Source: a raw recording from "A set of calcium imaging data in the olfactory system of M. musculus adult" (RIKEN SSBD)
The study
Two-photon GCaMP imaging of olfactory sensory neurons and of mitral/tufted cell dendrites in olfactory bulb glomeruli of living adult mice under controlled nasal airflow. Trials vary airflow rate, odor, dilution, and periodic versus continuous airflow.

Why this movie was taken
It is one trial of a concentration series in a tracheotomized mouse, with acetophenone 1:300 (odor and dilution inferred from the file label). GCaMP3 reports calcium in olfactory bulb, inferred to be mitral/tufted dendrites in glomeruli. Artificial sniffing, one cycle per 0.6 s (inferred). Stimulus times are not recorded; odor onset is put at about 55 s, inferred from sampled trials of the series; the end is not given. Both panels show the same 477 x 24 µm strip, 0.66 µm per pixel. Top: fluorescence (gray, fixed contrast). Bottom: dF/F against the 48-53 s mean: black no change, red +30%, yellow +80%, white +150% or more, blue -25%, cyan -50%. 211 frames, 0.104 s apart, each the mean of 3 scans, from 48.0 to 69.9 s of a 73 s recording. The dF/F panel is blurred (4 µm) and its scale can clip; detector offset, motion and bleaching are uncorrected.

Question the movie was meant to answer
Does fluorescence in this strip change around odor presentation at this dilution, and if so where, when and in which direction?

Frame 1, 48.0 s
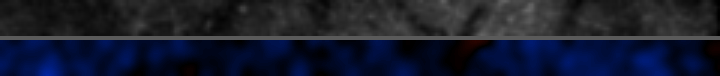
The strip crosses the input layer of a living mouse's olfactory bulb, where mitral and tufted cells send apical dendrites into glomeruli. Each glomerulus collects axons from sensory neurons sharing one odorant receptor. Those axons release glutamate onto the dendritic tufts, and the resulting depolarization and spikes admit calcium, which GCaMP3 reports, while periglomerular and granule cell inhibition can push activity below its resting level. The tracheotomy separates breathing from nasal airflow, so artificial sniffs, about one per 0.6 s, set the rhythm of input. Airflow alone can drive this circuit, because many sensory neurons also respond to pressure. The trial asks which glomeruli acetophenone at 1:300 excites or suppresses.

At this moment, before the inferred odor onset, the dendrites are at rest or between bouts of spontaneous or sniff-driven activity. Resting GCaMP3 fluorescence shows hazy neuropil of uneven brightness, strongest in a region right of center, cut by dark gaps that are probably blood vessels or glomerular borders. Calcium signal sits modestly below the 48–53 s mean along most of the strip, so this frame may catch a trough in ongoing activity, though one frame cannot show a rhythm. The faint rise beside a dark gap could be slight tissue movement.

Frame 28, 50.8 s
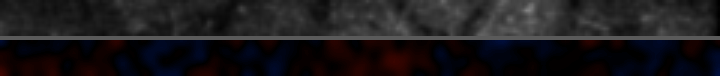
The artificial sniffs already drive the mitral and tufted dendrites, before any odor. Calcium rises and falls every 0.60 s, the inferred sniff period, and has done so for nearly five cycles. The swing is widest in the two outer regions, the darker end of the strip and the tissue on the far side of the brightest neuropil, at about 5–6% either side of the mean; elsewhere it is about 1–4%. The broad deficit at 48.0 s was one trough of this rhythm, and nearly the whole strip climbed out of it within about 0.3 s.

Pressure-sensitive sensory neurons probably fire with each pulse of air and release glutamate onto these tufts; sniff-locked activity without odor is well known in bulb output neurons (PMC7378796). The regions do not peak quite together. At 49.9 s the brightest neuropil was already up while the darker end was still low, and the darker end followed about 0.1 s later, so glomeruli may receive airflow input at slightly different phases.

The tissue shifts sideways by only about 0.1 µm or less, far too little to explain the swings, though a shift in depth cannot be excluded. No glomerulus holds a response, and these swings set the level an odor response must exceed.

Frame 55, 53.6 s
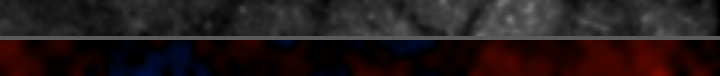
The dendrites keep following the sniffs, and no odor response has appeared. Calcium in the tissue beyond the brightest neuropil peaked at 51.2, 51.9, 52.4, 53.0 and 53.6 s, one peak per artificial sniff, and the darker end peaked in the same cycles, slightly later. The two highs at 51.3 and 53.6 s are four cycles apart, and the dips at 52.2 and 52.7 s are ordinary troughs between peaks.

Each air pulse probably makes pressure-sensitive sensory axons release glutamate, after which calcium extrusion and local inhibition lower the signal again. The brightest neuropil follows the same period with a smaller, less regular swing: at 52.2 s it had not yet fallen when both outer regions had. Such differences in size and timing suggest that glomeruli receive different amounts of airflow drive, although the tissue's own circuit could add delays.

The swing stays the same size from cycle to cycle, about 5–6% in the outer regions, so the rise now under way is another airflow response, not one evoked by acetophenone.

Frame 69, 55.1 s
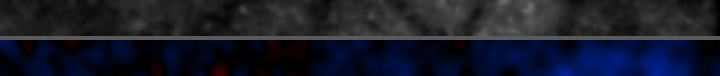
The dendrites show no odor response yet at the inferred onset; they are at the bottom of another sniff cycle. Calcium beyond the brightest neuropil fell to about 8% below the mean at 54.6 s, rose to about 4% above by 54.8–54.9 s and is now about 10% low, on schedule for the next trough. The darker end swings with it, slightly later, so these alternations are airflow-locked activity rather than random flicker.

The drops take only 0.2–0.3 s, but they are small, and tonic activity that lapses briefly between air pulses could produce them. GCaMP3 need not decay fully within a cycle. Sideways movement is too small to contribute much, though a pulse-linked change in depth remains possible.

The present deficit, deepest beyond the brightest neuropil, cannot be read as acetophenone-evoked inhibition, because it matches earlier troughs in size and timing. The test comes with the next air pulse: ordinary airflow should lift this tissue again within about 0.3 s.

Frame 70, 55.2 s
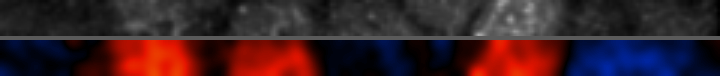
Dendritic tufts in three separate patches have abruptly filled with calcium, the first change well beyond the sniff-locked baseline. Within about 0.1 s, fluorescence went from near or slightly below rest to about 20–30% above it in two patches on the darker side and in the brightest neuropil. Each patch is about 60 µm wide, the size of a small glomerulus, while the tissue between them stayed near rest. Movement would hardly lift three bounded patches together and spare their neighbors.

The jump starts just as the sniff rhythm leaves its trough, when the next air pulse is due. That pulse probably carried acetophenone to sensory neurons whose receptors bind it, and their axons released glutamate onto these tufts in near synchrony. Airflow alone is unlikely, since the pulses before it moved these patches by only a few percent.

The tissue beyond the bright neuropil remains about 12% low. It is still close to its expected trough, so odor-evoked inhibition cannot yet be judged.

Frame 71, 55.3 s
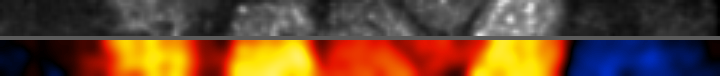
The response is still building, and a second group of glomeruli has joined it. Within about 0.1 s, dendritic calcium in the three early patches climbed to about 70–80% above rest. The tissue between the second patch and the brightest neuropil went from near rest to about 25–35% above. A dark oblique gap divides that tissue, so it is probably two glomeruli rather than spillover from their neighbors.

The later recruitment probably reflects sensory axons whose receptors bind acetophenone less strongly and so fire later in the inhalation, as in other bulb recordings. Slower circuit excitation could also delay it. GCaMP3's slow rise may exaggerate the lag, because a weak response takes longer to emerge from noise.

The tissue beyond the brightest neuropil should have begun rising with this air pulse, but it has sunk further, to about 14% below rest, past every trough before the odor. That missing rise is the first sign of odor-linked inhibition. The far darker end stays near rest, so the excitation is selective, which argues against whole-field movement.

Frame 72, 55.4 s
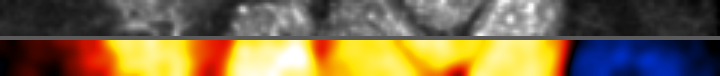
The later glomeruli have caught up, so nearly all the tissue from the first patch to the brightest neuropil is now strongly excited. In about 0.1 s, calcium in the tufts on both sides of the oblique gap went from roughly 25–35% to about 85–100% above rest. The early patches gained less, except the second, which is nearing 130%. The gap still lags, which supports two separate glomeruli.

This corrects my last note: the later pair is delayed but not weak. Their sensory axons probably fired later in the inhalation, or inhibition briefly held the tufts back.

Fluorescence also rose beside the first patch, fading over about 25 µm toward the darker end. That is wider than the 4 µm blur, so it may be sparse dendrites at the glomerulus's edge or out-of-focus light.

Beyond the brightest neuropil, calcium has kept sinking, to about 15% below rest, at the time when earlier sniffs brought it to a peak. The odor-carrying inhalation has therefore cancelled its usual airflow response. Lateral inhibition from the excited glomeruli is likely; acetophenone reducing the sensory neurons' own firing is also possible.

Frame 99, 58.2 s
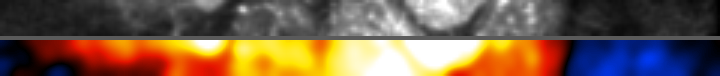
The glomeruli follow the sniffs in step but diverge in how long they stay excited. After the first surge, calcium in the late pair and the brightest neuropil stepped up again with the next inhalation near 55.9–56.0 s, and has since pulsed every 0.6 s. Peaks reached about 140–150% above rest in the first patch and brightest neuropil and about 200% in the second patch. The pulses ride on a sustained rise because calcium clears only partly between sniffs.

The late pair keeps its pulses, swinging by roughly 30–45 percentage points around a high level; the dip one partner appears to show now is a sniff trough shared by both. The brightest neuropil weakens sniff by sniff, with peaks of about 138, 130, 115, 84 and 49%. The first patch has fallen to about 40% and the second to about 80%. Since odor still drives the late pair each sniff, odor ending cannot explain this; sensory adaptation, presynaptic inhibition or local inhibition is likelier.

Between the first two patches, a rounded structure, about 20 µm across and cut by the strip's edge, brightened over about a second and remains high.

Beyond the brightest neuropil, calcium has stayed about 15–20% low for three seconds, with almost no sniff rhythm. Sustained inhibition now seems more likely than a focal shift.

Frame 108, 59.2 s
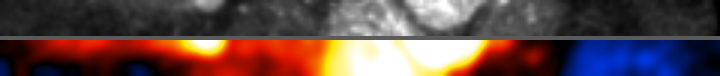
The early glomeruli have largely switched off while the late pair is still excited anew with every sniff. In one second, dendritic calcium fell from about 80% to 30% above rest in the second patch, from about 49% to 12% in the brightest neuropil and from about 40% to 15% in the first patch. The brightest neuropil did not simply decay: small bumps at 58.3 and 58.9 s continue its shrinking sniff response. Each inhalation therefore still reaches this glomerulus but excites it less, as expected from adaptation or growing inhibition.

Both late partners peaked at 58.4 s, dipped at 58.7 s and peaked again at 59.1 s. One swings between about 120% and 160%, the other between about 175% and 205%. The earlier slip I noted in one partner was a sniff trough. This timing continues the 0.6 s series since 55.5 s, so odor-driven sensory input is locked to the sniff and must still be arriving.

The suppression holds at about 15–19% although the adjacent glomerulus is nearly at rest. If it is lateral inhibition, the late pair or glomeruli outside the strip could be maintaining it.

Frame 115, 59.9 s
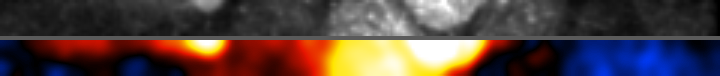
The late glomeruli are still being excited once per artificial sniff. In the partner nearer the second patch, dendritic calcium dipped to about 116% at 59.4 s, climbed to about 152% at 59.6 s and has fallen to about 109%; the other partner moves in step between about 170% and 207%. These are the latest of eight peaks about 0.6 s apart since 55.5 s, and the same period was present in the airflow rhythm before odor. Each inhalation therefore delivers fresh odor-driven glutamate, with calcium partly clearing in between. That favors continuing sensory input over recurrent excitation alone. Sideways movement of the tissue is far too small to make swings of this size.

Meanwhile the second patch slid from about 28% to 16% above rest, and the neuropil brightest at rest is essentially back to baseline with its pulses nearly gone. Since odor is still arriving, simple odor offset cannot explain their decline; adaptation or inhibition specific to each glomerulus is likelier.

The suppression beyond holds at about 15–19% with only a faint ripple. Air pulses that lifted this tissue by several percent before the odor now barely move it.

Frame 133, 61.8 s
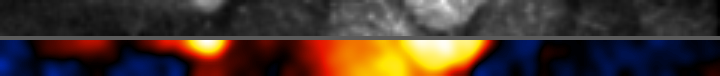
The tissue beyond the neuropil brightest at rest has abruptly escaped its suppression and followed a sniff again. Its calcium held about 14–19% below rest until 61.1 s, climbed to about 11% above at 61.5 s and is now about 5% low. That is one sniff-shaped pulse, starting higher than any before the odor, and it spared the adjacent glomerulus. The darker end, whose rhythm had also shrunk during the odor, is starting to pulse more strongly. Loss of odor-linked inhibition, with a brief rebound, explains a returning airflow response in both places. A thin process became clearer at the overshoot, but it was equally clear before the odor, so it does not argue for a focal shift.

The late pair peaked at 60.2, 60.8 and 61.4–61.5 s with troughs between, confirming its sniff locking. The last peak was weaker, and the partner nearer the second patch has now fallen to about 60% above rest. Release came one sniff before the late pair began to collapse. Odor has probably ended at about 61 s, removing inhibition first and excitation as the last odor cleared, but adaptation could also weaken the late pair. The rounded structure remains high.

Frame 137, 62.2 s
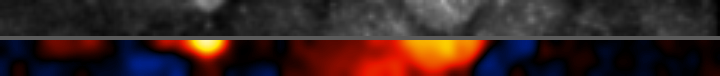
The late glomeruli are shutting down, apparently because acetophenone-driven input has stopped or become ineffective. In about 0.4 s, dendritic calcium fell from roughly 60% to 20–30% above rest across the partner nearer the second patch, though it stays higher toward the oblique gap. The other partner went from about 120% to about 60–70%. Both declined steadily. Their rhythm predicted another high near 62.0 s, and none came, yet the tissue in both outer regions rose slightly at that moment. A sniff therefore arrived without effective odor drive. Calcium extrusion and GCaMP3's decay probably set much of this slope, so the input may have ended before the signal shows it.

Beyond the neuropil brightest at rest, calcium is now a near-baseline patchwork. The overshoot was brief, and suppression has not returned, consistent with inhibition fading alongside excitation. Odor offset explains both most simply, though its time remains unrecorded.

The rounded structure has also begun to fall, from about 135% to just over 100%, but much more slowly than the late pair. It too seems to have lost its input, and slower calcium clearance or lingering firing could explain its lag.

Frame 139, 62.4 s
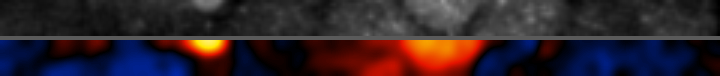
The late glomeruli keep winding down over these 0.2 s, with no sign of a new burst of sensory input. Dendritic calcium in the partner nearer the second patch slid to about 15% above rest, somewhat higher toward the oblique gap, while the other partner eased to about 50%. The decline is gradual, as expected if calcium extrusion and GCaMP3's slow decay now dominate.

The tissue in both outer regions has meanwhile dipped to about 4–7% below rest. They dip together because this is the trough between two air pulses: their sniff rhythm has come back at its pre-odor size. Airflow is therefore still reaching the nose while the odor-excited glomeruli no longer answer it, which supports loss of acetophenone rather than loss of sniffing.

The first patch, by contrast, is about 8% below rest and has been sinking steadily since 62 s, so its deficit may be a true undershoot. The other early glomeruli are close to rest.

The rounded structure has eased to about 95%, falling more slowly than the late pair.

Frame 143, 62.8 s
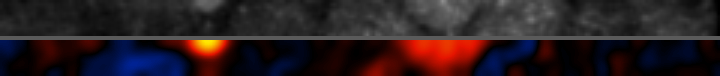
The late glomeruli keep returning to rest, and a second expected sniff peak has failed to appear. Their rhythm predicted a high near 62.6 s, but dendritic calcium in the farther partner fell without a bump from about 50% to 30–35% above rest. The partner nearer the second patch is close to baseline, with a little signal left only toward the oblique gap. At 62.6–62.7 s both outer regions did rise, by several percent, so the air pulse arrived and only the odor-driven response was missing. Two missed peaks make a single weak sniff unlikely and strengthen the case that odor drive has ended or lost its effect. The farther partner lost about half its signal in 0.4 s from 61.8 s and took slightly longer for the next halving, as expected if calcium extrusion and GCaMP3 decay now set the pace.

The rounded structure has fallen to about 70%, continuing its slow decline.

The dip beyond the neuropil brightest at rest lifted by 62.6 s, as the outer sniff rhythm predicts, so it was not renewed inhibition. The first patch stays 5–10% below rest through the same cycle, unlike that tissue.

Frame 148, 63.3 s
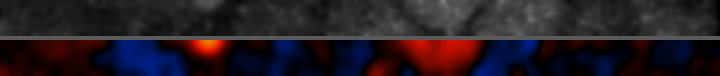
The last active dendrites keep losing calcium, but the farther late partner now does so more slowly. It hovered near 27–31% above rest until about 63.2 s and is now just over 20%, where my earlier halving rate predicted about 15%. Residual odor clearing from the nose, or lingering glutamate release, could sustain this tail. The strong sniff peak predicted near 63.2 s did not come, so it does not look like restored odor drive.

The rounded structure has dropped from about 70% to about 45%. It began falling with the late pair but needs about 1.0–1.4 s to lose half its signal, against 0.3–0.4 s in the pair's first fall, so it probably clears calcium more slowly or keeps firing for longer than nearby tufts.

The first patch has stayed about 7–11% below rest, and the near edge of the neuropil brightest at rest is slightly low. Post-response inhibition, afterhyperpolarization or reduced sensory drive is plausible, though bleaching or focal shift remains possible. The dips at the darker end and far beyond the bright neuropil lifted within 0.3 s because they are troughs of the airflow rhythm, whose latest peak came at about 63.3 s.

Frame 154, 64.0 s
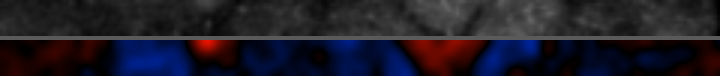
The formerly excited glomeruli are now at or below rest, except the farther late partner, whose calcium eased from about 21% to 13% above its pre-odor level. The fall is slow and without a bump, as expected from residual clearance with little new sniff-driven release. Its partner lost the last signal toward the oblique gap by about 63.6 s and then dipped about 6% below rest, while the rounded structure declined to about 25%.

The first patch stays about 10% low, and the near edge of the neuropil brightest at rest has sunk to about 8%. The undershoot now involves much of the previously excited tissue, while the darker end and the tissue far beyond swing around rest. This pattern argues against uniform bleaching and favors afterhyperpolarization, lingering local inhibition or weaker tonic input, though focal shift remains possible.

Both outer regions dipped together at 63.5–63.6 s and recovered by about 63.9 s. They are following the air pulses at the 0.6 s period seen before the odor, so this is neither random flicker nor renewed odor-evoked suppression.

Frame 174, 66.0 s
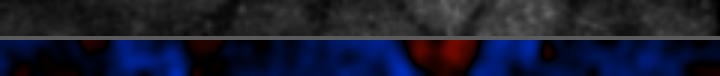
The excited glomeruli are settling below rest, while the farther late partner keeps a weak, uneven tail. Its dendritic calcium rebounded from about 13% to 21% above rest at 64.2–64.3 s, then showed smaller bumps near 64.9, 65.4 and 65.9 s and is now about 10%. The bumps come about one sniff apart, so small sniff-locked release from its sensory axons is plausible, perhaps from odor still leaving the nose. They fall when the outer regions are at their troughs, roughly half a cycle away from the airflow response there, which argues against a movement shared by the strip. They are only a few percent, however.

Both outer regions dipped at 64.2, 64.8, 65.4 and 66.0 s and rose between, the full airflow rhythm at its pre-odor size. By contrast, the partner nearer the second patch and the brightest neuropil, which swung by 2–3% with each sniff before the odor, now barely move. The tufts that responded to odor have thus lost their airflow response as well as sitting about 8–10% low. That favors lasting inhibition or reduced sensory release over a simple focal shift or bleaching.

The first patch also stays about 10% low. The rounded structure has sunk almost to rest.

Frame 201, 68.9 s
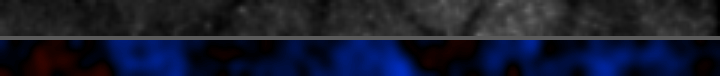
The last odor-excited dendrites have almost returned to rest, while the tissue at both ends keeps answering each sniff. The farther late partner eased from about 10% to 2% above its pre-odor level without another clear rebound, so the weak release I proposed at 64.3 s apparently faded out.

At the darker end, calcium peaked at 66.3, 66.9, 67.5, 68.1 and 68.7 s, at about 12% above rest and then slightly less, falling back to near rest each time. The pulses weaken at the first patch's border. The tissue beyond the neuropil brightest at rest pulses at the same 0.6 s period, leading by about 0.1 s and now near a trough at about 8–9% below rest. Pressure-sensitive sensory axons probably drive both, at slightly different phases. What looked like one slow rise at each end is a series of airflow responses.

The first patch, the partner nearer the second patch and the near edge of the brightest neuropil hold about 6–12% low. The first patch still shows a weak sniff swing; the other two show almost none. After more than five seconds, brief afterhyperpolarization seems unlikely. Lasting inhibition or reduced sensory release fits both the deficit and the lost rhythm, though bleaching could add to it.

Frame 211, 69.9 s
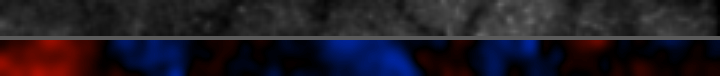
The odor-excited tufts rest quietly in the final second, while the tissue at both ends goes on following the sniffs. Calcium at the darker end rose about 12% by 69.3 s, fell to rest at 69.6 s and is now about 13–14% up, again weakening near the first patch's border. The two highs are one sniff apart and continue the series that runs through the recording, so pressure-sensitive sensory axons are probably driving these dendrites. The tissue beyond the neuropil brightest at rest dipped at 69.6 s and recovered by 69.9 s in the same rhythm. Nothing in the timing needs movement, although depth was not tested.

The partner nearer the second patch remains about 10% low with no sniff swing, the first patch is 5–10% low with a weak one, and the brightest neuropil is about 5% low. The farther partner is within a few percent of rest. Odor-linked excitation has therefore ended, and airflow drive has recovered at both ends but not in the tufts that responded most. The deficit and lost rhythm point to lasting inhibition or reduced sensory release in those glomeruli, which this recording cannot tell apart.

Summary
Mitral and tufted dendrites receive glutamate from sensory axons sorted by odorant receptor, and local inhibition shapes the calcium that GCaMP3 reports. From 48.0 to 55.1 s the dendrites followed the artificial sniffs: calcium swung every 0.60 s, by about 5–6% in the two outer regions and 1–4% elsewhere, probably through pressure-sensitive sensory neurons. At 55.2 s three glomerulus-sized patches were excited together as an air pulse was due. A probable pair of glomeruli between the second patch and the neuropil brightest at rest followed at 55.3 s and caught up by 55.4 s. Peaks reached about 140–215% above rest. The early three then faded by about 59–60 s, while the late pair was excited anew by every sniff, eleven in all, until 61.4–61.5 s. Tissue beyond the brightest neuropil lost its rhythm and stayed about 15–19% low until 61.1 s, then overshot at 61.5 s and resumed following the sniffs. The late pair collapsed from about 61.6 s, one partner keeping a weak tail past 66 s. Afterward several formerly active tufts sat about 5–12% low and had lost much or all of their sniff rhythm.

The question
Yes for where, when and in which direction; the cause is inferred. The jump at 55.2–55.4 s far exceeds the sniff rhythm before it. The increase occupies about five glomerulus-sized territories and spares most of both outer regions. A decrease beyond the brightest neuropil lasts from 55.3 to 61.1 s. It starts from an ordinary trough, but the next rise fails and the level sinks below every earlier trough, so odor-linked inhibition is well supported. In another trial of the series at 1:8100, the same territories rose and the same region fell, from about 57.0 to 63.0 s. Both trials thus fit an odor period of about six seconds. Without a clean-air trial or recorded valve times, odor specificity is not proven, and two trials do not give a concentration curve.

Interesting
1. The early glomeruli faded while the late pair kept responding to each sniff, so the odor had not ended. At 1:8100 the second patch and the brightest neuropil lasted much longer, taking about 4.8 and 6.3 s to fall by half instead of about 2.9 and 2.8 s, while the first patch did not differ. Stronger drive may bring on adaptation or inhibition in the most sensitive glomeruli; output glomeruli that respond less to more odor are common (PMC11908152). Imaging sensory axon terminals alongside the dendrites would separate input from circuit effects.

2. Odor silenced the airflow response in tissue it did not excite. Beyond the brightest neuropil the rhythm fell from about 6% to about 1%, and it shrank at the darker end too, although the late pair was still pulsing with each sniff. It returned with an overshoot, which was larger at 1:8100. Excitation and suppression rising together across glomeruli is known (PMC11908152), so lateral inhibition is likely, but the odor could also reduce sensory firing directly. Sideways motion is too small to explain it; a calcium-insensitive reference would test depth, and silencing local interneurons would test inhibition.

3. A rounded structure brightened over about a second and began falling with the late pair, but took about 1.0–1.4 s to lose half its signal, against 0.3–0.4 s at first in the pair. It is about 20 µm across and cut by the strip's edge. Cell bodies in this layer have a median diameter of about 6–10 µm (PMC6096045), so it may be the edge of another glomerulus or several cells rather than one cell body. Its identity is a guess; a wider field and a z-stack would resolve it.

